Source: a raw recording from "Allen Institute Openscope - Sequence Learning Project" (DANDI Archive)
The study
Head-fixed mice on a running wheel passively watch three 2 s greyscale natural movie clips (A, B, C) while a multi-plane two-photon microscope images four visual cortical areas at two depths each. Random-order sessions precede and follow training in the fixed order A-B-C. The authors ask whether cortical neurons come to predict a learned sequence, and whether this is common to several areas.

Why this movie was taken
It is one of many recordings, not chosen for its content. It comes from a training session (repeats 235-245 of 500, 24 min in; two earlier training sessions on record). Awake female mouse 687158, 131 days old, Cux2-CreERT2;Camk2a-tTA;Ai93: GCaMP6f in upper-layer excitatory neurons, brighter when a cell fires. Lateromedial visual cortex (LM), one plane 257 µm deep. Left: fluorescence. Right: same field as dF/F against each pixel's median in this clip, black 0% to white +77%; flickering speckle is noise. 142 frames, about 0.42 s apart, 0-59.32 s; each averages 4 raw frames; motion-corrected, cropped, shrunk and smoothed. Pixels 1.2 µm. Clips run back to back: A starts at 0.8 s, B 2.8, C 4.8, then every 6 s or so. Recorded running speed is 0 throughout.

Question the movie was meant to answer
Which cells change in brightness, when, and is there any relation to the clips or their order?

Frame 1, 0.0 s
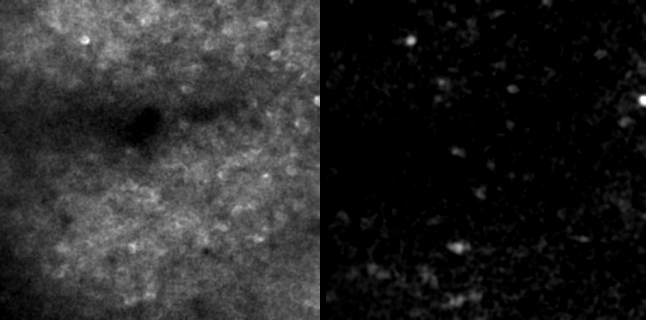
This is a sheet of upper-layer excitatory neurons in the lateromedial area, a higher visual area that receives strong input from primary visual cortex as well as feedback and local recurrent input. When one of these cells fires, calcium enters through voltage-gated channels and binds GCaMP6f. In other work the signal rises within about a tenth of a second and decays over several tenths or longer, so each frame blends recent spikes. Small bright somata sit in a haze of labelled dendrites and axons, the neuropil, and the dark band with its darker core is probably a blood vessel blocking the light.

The experiment asks whether repeated A-B-C order makes cells respond selectively to a clip, or anticipate the next one. By the schedule, clip C is now about 1.2 s old and A is due in 0.8 s.

Activity is sparse: one cell at an edge of the field is far above its own median, a compact cell on the far side of the vessel and another deep in the opposite half are moderately raised, and most others are near baseline. The faint, patchy rise in the neuropil may be weak shared input or noise. One frame cannot tie any of this to C; that needs recurrence across repeats.

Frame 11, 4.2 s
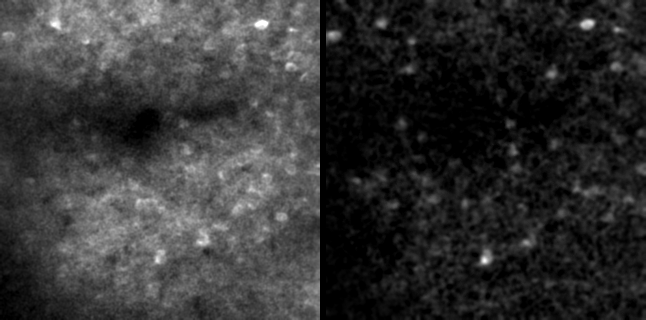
Activity passes from one small group of neurons to another as A gives way to B, rather than the whole population firing together. Around A's onset four cells clustered on one side of the vessel are raised; one fades by the next sample, while the roundest peaks near 1.3 s and decays over about a second, as expected for calcium clearance after a burst. Late in A, at 2.1 s, a different neuron fires strongly enough to light its proximal dendrites, probably through back-propagating spikes. It is still bright as B begins and nearly gone by 3.4 s. By 4.2 s, mid-B, other somata are active and the whole field is about a fifth brighter than at 2.5 s. So broad a rise suggests shared synaptic input or a change in arousal beneath the separate bursts.

This could reflect cells tuned to particular moments of the clips, but spontaneous firing fits equally well. The first group may also carry late-C activity, since a frame blends 0.4 s, so anticipation cannot be claimed.

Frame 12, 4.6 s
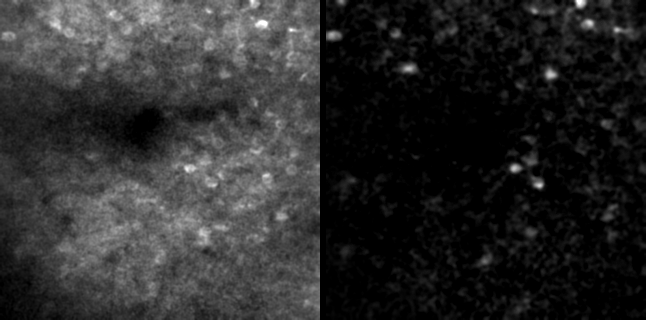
Activity is handed on again as B ends, with some neurons falling silent while others start firing. One of the two somata strongest in mid-B loses more than half of its signal in one sample, while the other dims only slightly. The first fits a short burst that has stopped, with GCaMP6f releasing its calcium. Meanwhile two neighbouring neurons just beyond the vessel brighten sharply, one from a faint rise and the other from near baseline. Two cells on the opposite side of the vessel strengthen, another at the field edge switches on, and a thin process, probably a dendrite, brightens too.

The field-wide rise of 4.2 s falls back by about 7% even as these somata brighten, so individual firing, not a field-wide brightening, explains them. The two neighbours may share local or feedforward input, but one coincidence cannot show that.

C is due at 4.8 s, and this averaged sample may include its onset. The cells could therefore be responding to late B, to C, or firing spontaneously; anticipation of C would need recurrence across repeats.

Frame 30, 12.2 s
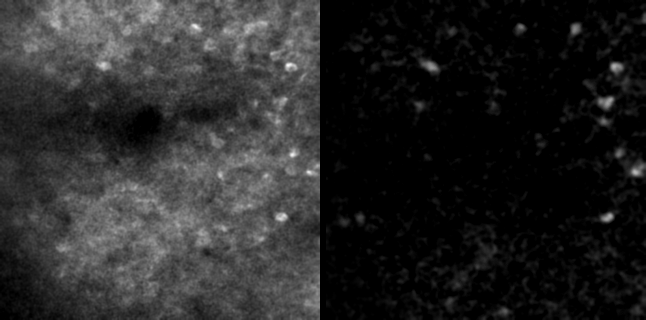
Several neurons now fire again at the moment of the sequence at which they fired one repeat earlier, the first sign of a link to the clips. The earlier-rising of the two neighbours near C's onset at 4.6 s is silent through C, A and most of B, rises faintly at 10.5 s and is intense at 10.9 s, as C returns. Its partner stays dim, while another nearby cell, faint before, is strong. A soma active about 1.0 s into B at 3.8 s peaks at 10.1 s, 1.3 s into B; one beyond the vessel's dark core repeats at the same times but also fires in A. A cell that was raised at A's onset at 0.8 s bursts at 6.7 s, as A returns. A fourth, strong in mid-C at 5.9 s, is strong again at 11.8 s, but it was also active through A.

These cells may prefer moments of the clips, though two repeats do not exclude chance. The C-onset cell begins with a faint rise in late B, so anticipation and late-B or early-C responses cannot be separated.

Other firing crosses clip boundaries. One cell is active before A at 5.9 s and stronger at 7.2 s. Another, intense at 7.2 s with a dendrite lit nearby in time, stays bright at 8.4 s, probably from repeated spiking, and fades by 9.7 s. By 12.2 s a mostly different set is active.

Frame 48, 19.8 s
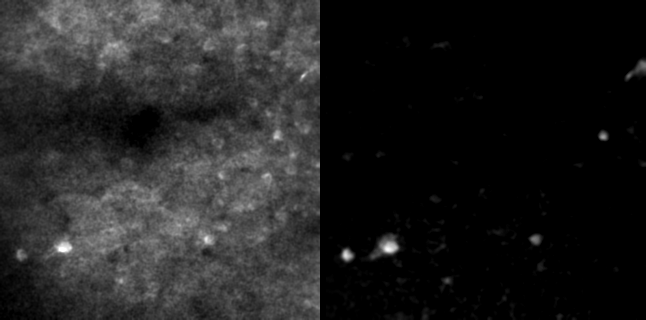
The local network becomes quieter, but some of its remaining firing repeats at the same moments of the sequence. The cell that fired at A's onset at 0.8 and 6.7 s does so a third time at 13.0 s. Early in A, at 13.5 s, two cells are strongly active and one lights a process, but both have faded or are fading by 14.7 s. Another cell peaks late in A (14.7 s), is silent by 16.0 s, then fires strongly again in A at 19.4 s, already declining at 19.8 s. That makes it an A-preferring candidate, at differing moments.

At C's onset (16.8 s) the neuron that fired there at 4.6 and 10.9 s is raised for the third time running, more weakly, which supports a C-onset link. Two deep somata then burst together in mid-C, at 17.7 s, and one repeats in A.

Other cells argue against clip tuning: one bursts early in B (15.1 s) with a long dendrite lit, decays through C, then fires again through A. At the field edge, a probable dendrite stays bright from B into C, dims, then recovers, suggesting renewed spiking.

Field-wide fluorescence sinks from 13 s and stays low, perhaps from reduced shared input or arousal, or a slight focus shift.

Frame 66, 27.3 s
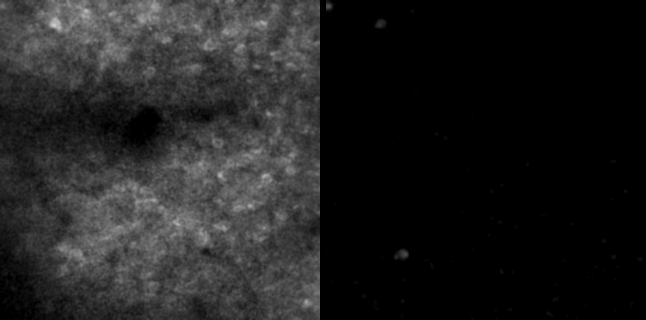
The local network works through brief, separate bursts and then falls nearly silent. The neuron that burst in mid-A stays moderately bright through B, until 22.3 s, which is long for calcium clearance alone and suggests continued spiking. Its neighbour is already quiet at 21.0 s. Another cell is intense only late in A, at 20.2-20.6 s.

One neuron fires strongly in B (21.9-22.3 s) with a dendrite lit, is back at baseline in C (23.6 s), then fires again as A begins (24.8 s). It is the cell that fired at A's onset at 0.8, 6.7 and 13.0 s. It missed the onset at 18.8 s, so four of five A onsets have recruited it; the B burst means that it is not selective for A alone. The early C-onset cell, in contrast, stays silent at 22.8 s.

Several scattered cells rise in C, most of them modestly, and nearly all have faded by 24.0 s. In late A (26.1 s) no soma is strongly active and the mid-A candidate does not recur, weakening that link. By 27.3 s, early in B, only two somata are modestly raised.

Field-wide fluorescence drops from 23.1 s to its lowest level at 26.5 s, across C and A. Reduced shared input or arousal is possible; running, recorded as zero, cannot account for it.

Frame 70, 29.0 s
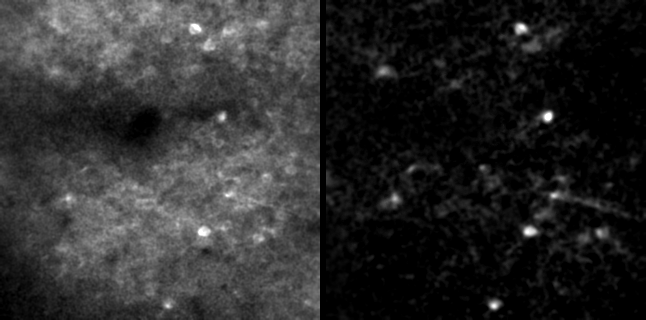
The local network goes from near silence to its most widespread activity in several seconds, just as B gives way to C (28.8 s). The two neurons raised at 27.3 s fade, and mid-B brings only weak, short-lived rises. At 28.6 s, before C is due, one neuron deep in the half beyond the vessel fires strongly, and it is already weaker at 29.0 s. In that sample several separated somata brighten together, including one beside the vessel that was only faint before. A long thin process, probably a dendrite, also appears, and the neuropil rises in a fine mesh, lifting the whole field by about a tenth.

Near-synchronous firing fits shared feedforward input at the clip change, or a brief arousal or movement-related event. However, the outlines of many resting somata change too, so brain movement through the focal plane may add to it; there is no sideways displacement.

The vessel-side soma also fired just after C's onset at 5.0 s, and a bright soma across the vessel fired in C at 11.8 s and weakly at 23.1 s, so a C link gains support in these cells. The earlier C-onset cell is silent again. Anticipation cannot be claimed: the early deep cell is a single strong case, and the 29.0 s sample probably spans the onset.

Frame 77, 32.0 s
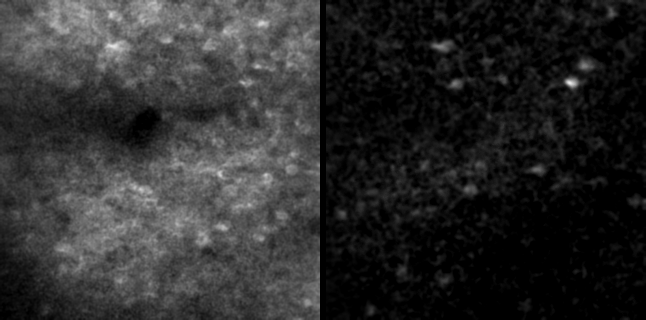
The burst of shared activity at C's onset collapses within one sample, and the network returns to sparse firing. By 29.4 s the vessel-side cell is faint and the long process and neuropil mesh are gone. Clearance after a brief burst could do this to a soma, but the joint loss strengthens the case that brain movement contributed to the 29.0 s picture.

Real firing continues in a few cells. Early in C, beside a neuron that is already fading, a neighbour not clearly raised before bursts strongly, then declines over about a second, as GCaMP6f should while calcium is cleared. On the other side of the vessel, one neuron stays bright until 29.9 s, probably from repeated spikes.

As A begins (30.8 s), two cells near the field edge brighten moderately by 31.1 s. By 32.0 s, mid-A, a mostly different set of cells is modestly raised, with a faint diffuse neuropil rise that could be weak shared input or a focus shift. No cell shows clear A tuning.

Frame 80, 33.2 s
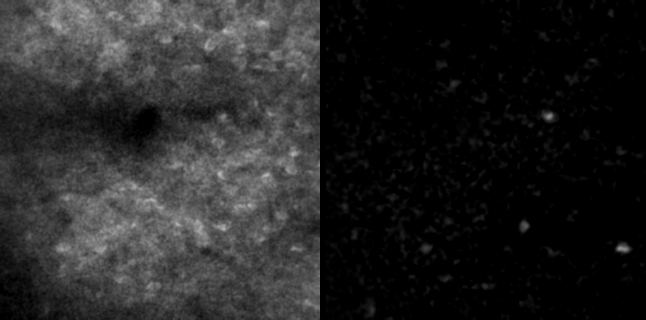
The local network hands over from one small set of neurons to another as A gives way to B (32.8 s), with little overlap. The strongest mid-A cell, near the field edge, dims by 32.4 s and is only faint by 32.8 s, and a second cell that holds its signal through late A drops just as quickly. Both fit bursts that have ended, with GCaMP6f releasing calcium.

The incoming cells do not start together. One deep in the half beyond the vessel is already faintly raised in late A and strengthens into B. Another, beside the end of the vessel, appears in the sample around B's onset and is brighter at 33.2 s, when a third switches on at the field edge. The vessel-side cell is the one that fired at C's onset at 29.0 s, so it is not confined to C. This staggering argues against one synchronous volley at the clip change, and the early rise is too weak to call anticipation.

The diffuse neuropil rise disappears by 32.8 s, taking about 7% off the field's brightness. The resting somata keep the same pattern over these samples, so less shared input is a likelier cause than a focus shift.

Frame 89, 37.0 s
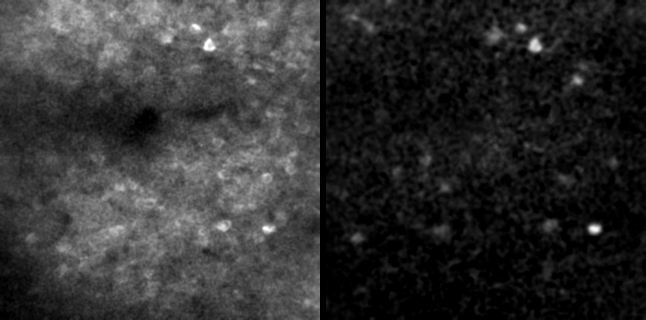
The local network goes from near silence in mid-B to its strongest firing for several seconds, and this starts before C is due (34.8 s). At 33.7 s almost no soma is raised. By 34.5 s several scattered cells are bright, including the one beside the vessel's end, which had dimmed and now fires again. At the field edge many branches light together, probably the dendrites of one neuron whose soma lies outside the view. Back-propagating spikes or a dendritic calcium spike could do this, and the arbor is almost dark by 35.3 s.

Through C, activity passes between cells. One neuron is intense from 35.3 to 35.8 s, then decays. It is the cell across the vessel that burst in C at 11.8 and 29.0-29.4 s and rose weakly at 23.1 s, so it has now fired in four of six C clips, and a C preference is plausible. The vessel-side cell, too, repeats its firing around C's onset. Two well-separated somata are intense at 36.2 s, but only one stays bright at 37.0 s, just after A begins, when a neuron next to the fading early-C cell also fires strongly.

The late-B rise could be a response to B, anticipation of C, or arousal. One repeat cannot separate these, and the staggered C firing does not suit a single onset volley.

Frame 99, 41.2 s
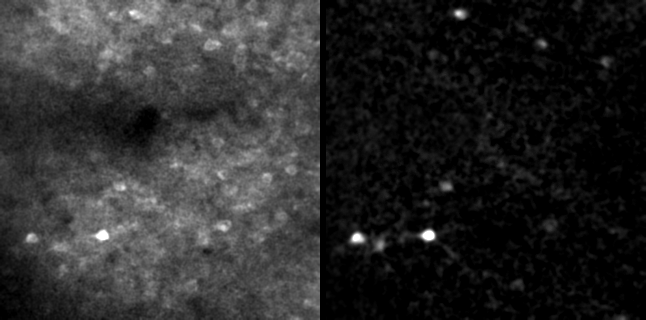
The network passes activity through brief bursts in single cells, then two neurons burst as C begins (40.9 s). The two strong cells of early A are weak by 37.9 s, and a neuron deep in the half beyond the vessel takes over through late A, fading by 39.1 s. Several neurons near the field edge rise modestly together at 38.3 s, possibly from shared input, while another near that edge brightens at 39.1 s and is dark by 40.0 s.

One neuron, briefly raised at the end of A, is faint in early B, then climbs to intense at 40.4 s with a thin process, probably a dendrite, lit. This buildup suggests repeated spiking; by 41.2 s most of its signal has cleared.

The two C cells were not clearly raised at 40.4 s, start together at 40.8 s and are intense at 41.2 s, which favours a response to C or spontaneous firing over anticipation. Both also fired in the previous C, one intensely at 36.2 s and one weakly at 35.8 s; the weak signal that the first carried into A at 37.0 s was its decay. Two successive repeats make a C preference plausible.

Field-wide fluorescence does not step up here, unlike at 29.0 s, so this C onset brings sparse firing without a field-wide rise.

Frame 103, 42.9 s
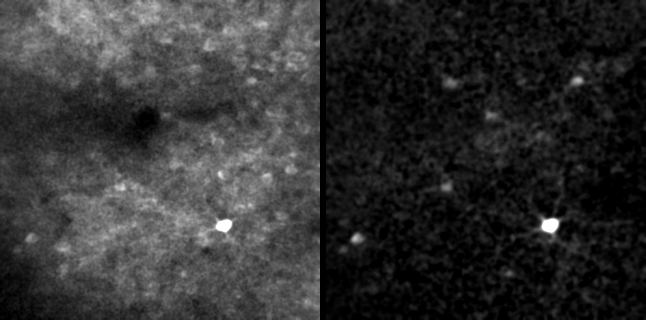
One neuron in the half beyond the vessel fires in two bouts across the C-to-A transition (42.8 s). Faint at 41.2 s, it bursts in mid-C by 41.7 s with a process lit, probably a dendrite. By 42.5 s it has lost much of its signal, then it surges at 42.9 s with several proximal dendrites bright. That rebound needs new spikes, probably back-propagating ones. The same cell burst at 29.4 s, also in the first second of C, so its first bout may be clip-driven; the second may span A's onset, leaving late-C drive, a response to A and spontaneous bursting all possible. A deeper soma raised at 41.7 s, 0.8 s into C, had peaked in the previous C at nearly the same moment (35.8 s).

The two earlier C cells diverge: one fades to baseline by 42.9 s, while the other stays bright through 42.5 s, probably from continued spiking, with two close neighbours briefly co-active.

A branched dendritic arbor at the field edge flashes at 42.1 s and is nearly gone by the next sample, resembling the 34.5 s event. If it is the same arbor, firing in late B then C argues against single-clip tuning. A vessel-side cell also rises late in C, with only faint diffuse neuropil brightening by 42.9 s.

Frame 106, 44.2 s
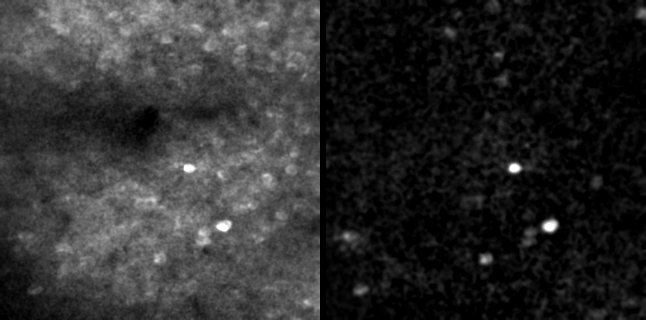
The neuron that surged at A's onset ends its bout slowly while the network hands firing to other cells during A (42.8-44.8 s). Its dendrites fade between 42.9 and 43.8 s, but its soma is clearly dimmer only by 44.2 s. Thin dendrites have more membrane per volume and generally clear calcium faster. The soma may also have kept spiking, or begun to decline unseen while its signal exceeded the display limit.

Most other cells raised at the C-to-A transition are faint or gone by 43.3 s, so that activity did not recruit lasting firing. A soma with a short process, probably a dendrite, brightens at 43.8 s and then weakens. A neuron between the vessel and the fading cell is faintly raised at 43.8 s and intense by 44.2 s, 1.4 s into A, as another soma deeper in that half switches on moderately.

The faint neuropil patch beside the vessel also disappears, so no field-wide rise accompanies this late firing. The intense mid-A neuron lies exactly where the early C-onset cell fired at 4.6, 10.9 and 16.8 s. If it is the same cell, it is not selective for C: it may follow two moments of the sequence, have changed its preferred moment, or be bursting spontaneously here.

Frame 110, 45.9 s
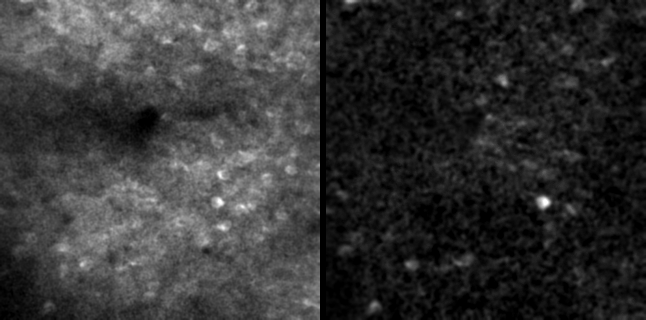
Firing passes from the mid-A neurons to a new cell as B replaces A (44.8 s), and the old signals outlast the clip that they began in. The neuron that surged at A's onset dims stepwise to near baseline by 45.9 s. The mid-A cell holds through 44.6 s, is still bright at 45.0 s and is gone by 45.9 s. Both look like calcium clearance after strong bursts, so their light during B need not mean that they respond to B.

Around B's onset a close neighbour of the mid-A cell brightens for one sample, as do two small somata across the vessel, probably brief, weak spiking. A soma lying between the two fading cells is dark at 45.0 s, bright at 45.4 s and stays so at 45.9 s, suggesting repeated spikes. It also fired in the previous B, 0.7 s in (39.5 s), once late in B at 10.5 s and faintly in B at 27.8 s, and hardly at all in A or C. It is therefore a good candidate for a B-preferring cell, though it skipped other B clips.

By 45.9 s a faint neuropil mesh appears beside the vessel, from weak shared input or a slight focus shift.

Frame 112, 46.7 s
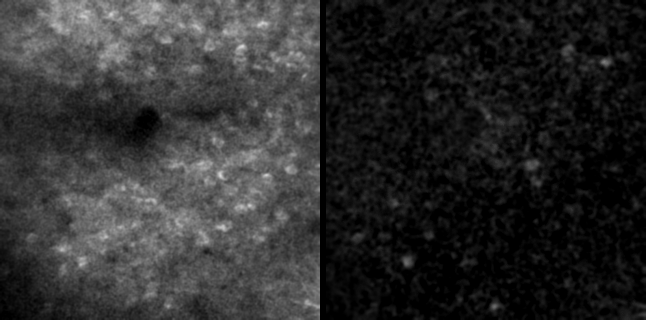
Firing moves through a few neurons in the second half of B, then the network goes nearly quiet just before C is due (46.9 s). The B-preferring candidate loses most of its signal by 46.3 s and is at baseline by 46.7 s, so its bout ended within B. A neuron nearer the vessel, at most faintly raised at 45.9 s, brightens strongly at 46.3 s with a weaker close neighbour. Only a dim trace of the stronger one remains at 46.7 s, fitting a brief burst.

At 46.3 s a branched dendritic arbor at the field edge lights along several converging branches and is almost dark one sample later. The branches light together, so back-propagating spikes or a dendritic calcium spike probably drove it. If this is the arbor of 34.5 and 42.1 s, it has fired twice in late B and once in C, which is a weak B preference at most.

One soma deep in the half beyond the vessel stays moderately raised. Another, at the site that fired strongly just before C at 28.6 s, is weakly raised at 46.7 s, at the same moment of the sequence. No wider rise precedes C, unlike at 34.5 s, so that broad late-B activity was not a reliable anticipatory response.

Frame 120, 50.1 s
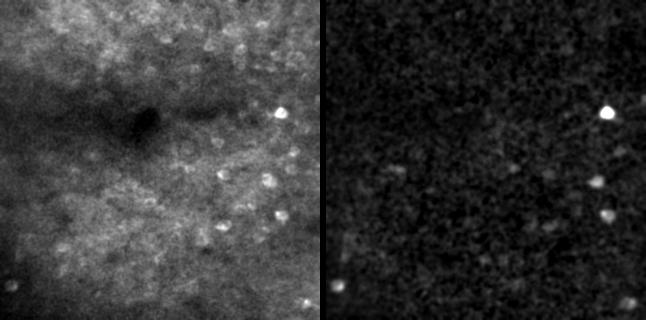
The network moves from near silence into separate bursts through C and then A. One neuron is intense at 47.1 s, just after C begins (46.9 s), at what appears to be the site that kept a dim trace from late B. If so, this needs new spikes and spans both clips. It has mostly cleared by 48.0 s.

The field-edge dendritic branches flash again at 47.5 s, about 0.6 s into C, and are fading at 48.0 s. If they are the same arbor, it has now fired twice in late B and twice in C at different delays, so it shows no single-clip preference, although none of its flashes fell in A.

Late in C, a nearby neuron and one across the vessel strengthen together as faint neuropil rises beside the vessel, possibly from shared input. A neighbour nearer the field edge stays raised from 48.0 s and brightens by 50.1 s, suggesting continued spiking.

During A (from 48.9 s), one soma peaks at 49.6 s and fades. It is the cell that surged across the C-to-A transition at 41.7-42.9 s, so it can fire in either clip. By 50.1 s the neuron near the vessel's end, only faint before, is intense, and two others switch on. This is too early for B's onset, but does not establish A tuning.

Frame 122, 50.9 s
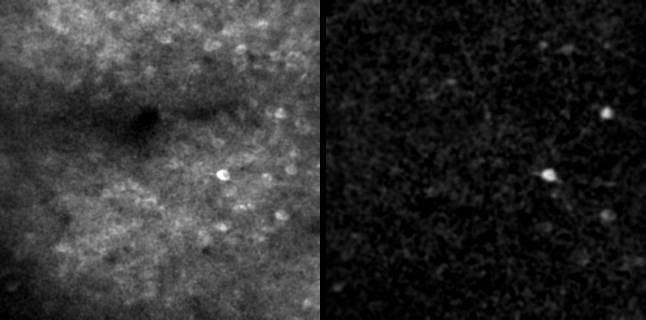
Firing shifts from several cells in late A to one neuron that bursts around B's onset (50.8 s). That neuron, at most faintly raised at 50.1 s and near baseline at 50.5 s, is strongly bright by 50.9 s, with short processes lit on opposite sides of its soma. These are probably proximal dendrites carrying back-propagating spikes. No rise is seen in the preceding sample, which gives no support for anticipation of B, but this sample may span the onset, so late-A drive, an early-B response and spontaneous firing all remain possible.

The neuron near the vessel's end stays intense through 50.5 s and is clearly dimmer at 50.9 s, consistent with calcium clearance after its A burst. Two neighbours lose most of their signal by 50.5 s, as brief bursts can, but one recovers slightly afterward, so weak spiking or a focus shift may contribute. Another soma brightens only at 50.5 s. The neuropil stays low, so B's onset brings no field-wide response.

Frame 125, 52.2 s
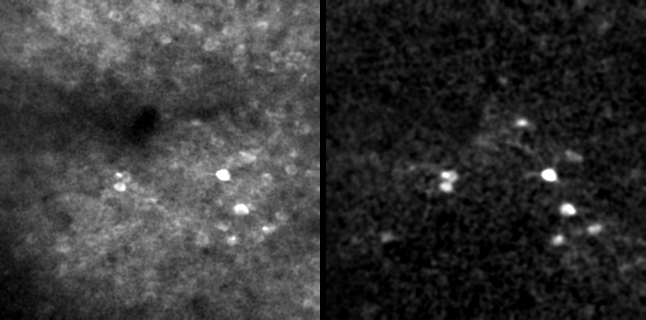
During the second half of B, the network recruits a growing set of neurons on one side of the vessel, while the opposite side stays quiet. The neuron that burst around B's onset falls to a faint signal by 51.3 s, recovers by 51.7 s and is intense with a process lit by 52.2 s, so it must have spiked again. Its bout therefore continues well within B, although the onset drive remains unclear.

Recruitment is staggered: one of two adjoining somata rises at 51.3 s and its partner follows, while another neuron builds from 51.7 s to intense. Two more somata and one near the vessel switch on by 52.2 s. Other cells flash for only one sample, and the late-A cell near the vessel's end clears.

Some of these cells have fired at this stage of B before. The first of the adjoining somata was intense in late B at 40.4 s. One of the two somata of 52.2 s fired in B at 3.8 and 10.1 s and weakly at 21.9 and 40.4 s. The B-preferring candidate flashes at 51.7 s, its third B clip running. Part of this recruitment is thus probably driven by B, although mid-B at 33.7 s was nearly silent.

Faint neuropil near the vessel rises alongside, suggesting shared input, recurrent excitation or arousal. C is still 0.7 s away, so its onset cannot be the cause, and anticipation remains unproven.

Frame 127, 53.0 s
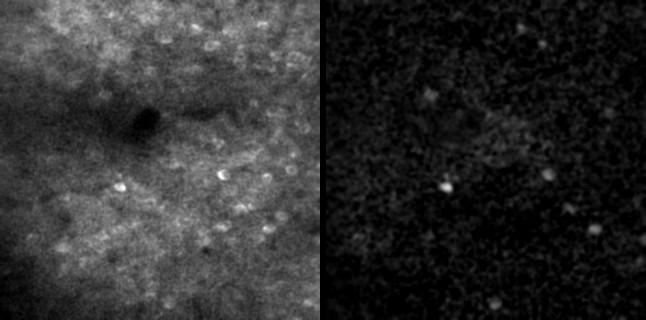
The group recruited in late B stops firing together, around or just before C's onset (52.9 s), and C opens on a sparse network. The neuron that had been bursting since B's onset loses much of its signal by 52.6 s and is dim by 53.0 s. Its strong neighbour and the cell near the vessel follow the same course, consistent with a shared loss of drive and calcium clearance. A slight focus shift may add to this, since more resting somata become distinct by 53.0 s.

The exception is the lower of the adjoining somata: it reaches its peak at 52.6 s as its partner fades, so it fired on independently, and it is still bright but declining at 53.0 s. Another late-B neuron dips, then partly recovers, suggesting renewed weak spiking.

A few other cells rise at 52.6 s, then mostly weaken. One, deep in the half beyond the vessel, is the soma that fired at 28.6 s and weakly at 46.7 s, each time 0.2-0.3 s before C. Activity there is what anticipation would predict, but a response to the end of B explains it equally well in a fixed order. The wider late-B activity did not build into C, which weakens anticipation by the group, and no new C-onset volley appears.

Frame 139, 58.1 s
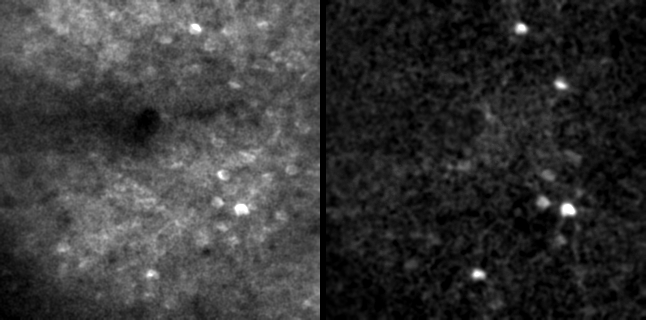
The network stays sparse through C and A, then recruits a few strong cells in B (from 56.9 s), and many of these cells repeat earlier timing. In mid-C, several scattered neurons rise. One near the field edge peaks at 54.3 s and a second peaks at 53.8 s: they are the pair that fired in C at 35.8-36.2 and 41.2 s, now active together for the third time. A deeper cell, strong late in C at 54.3 s, did the same at 42.5 s. All are faint or gone by 55.5 s, after A begins. A brings brief separate bursts, and its onset evokes no volley. One burst, at 56.4 s, is at the site that was intense at the same stage of A at 44.2 s.

Two neurons across the vessel, quiet in late A, fire by 57.2 s. One stays bright to 58.1 s as the other strengthens, suggesting continued spiking. The B-preferring candidate fires at 57.6 s, its fourth B clip running, and is fading by 58.1 s beside an intense neighbour, with another cell deeper in that half. The intense cell was one of the strongest at 52.2 s, also 1.3 s into B. This supports a B-related drive in some cells, but the side across the vessel was quiet at 52.2 s, so the ensemble is only partly reproduced. C is still 0.8 s away; anticipation remains unproven.

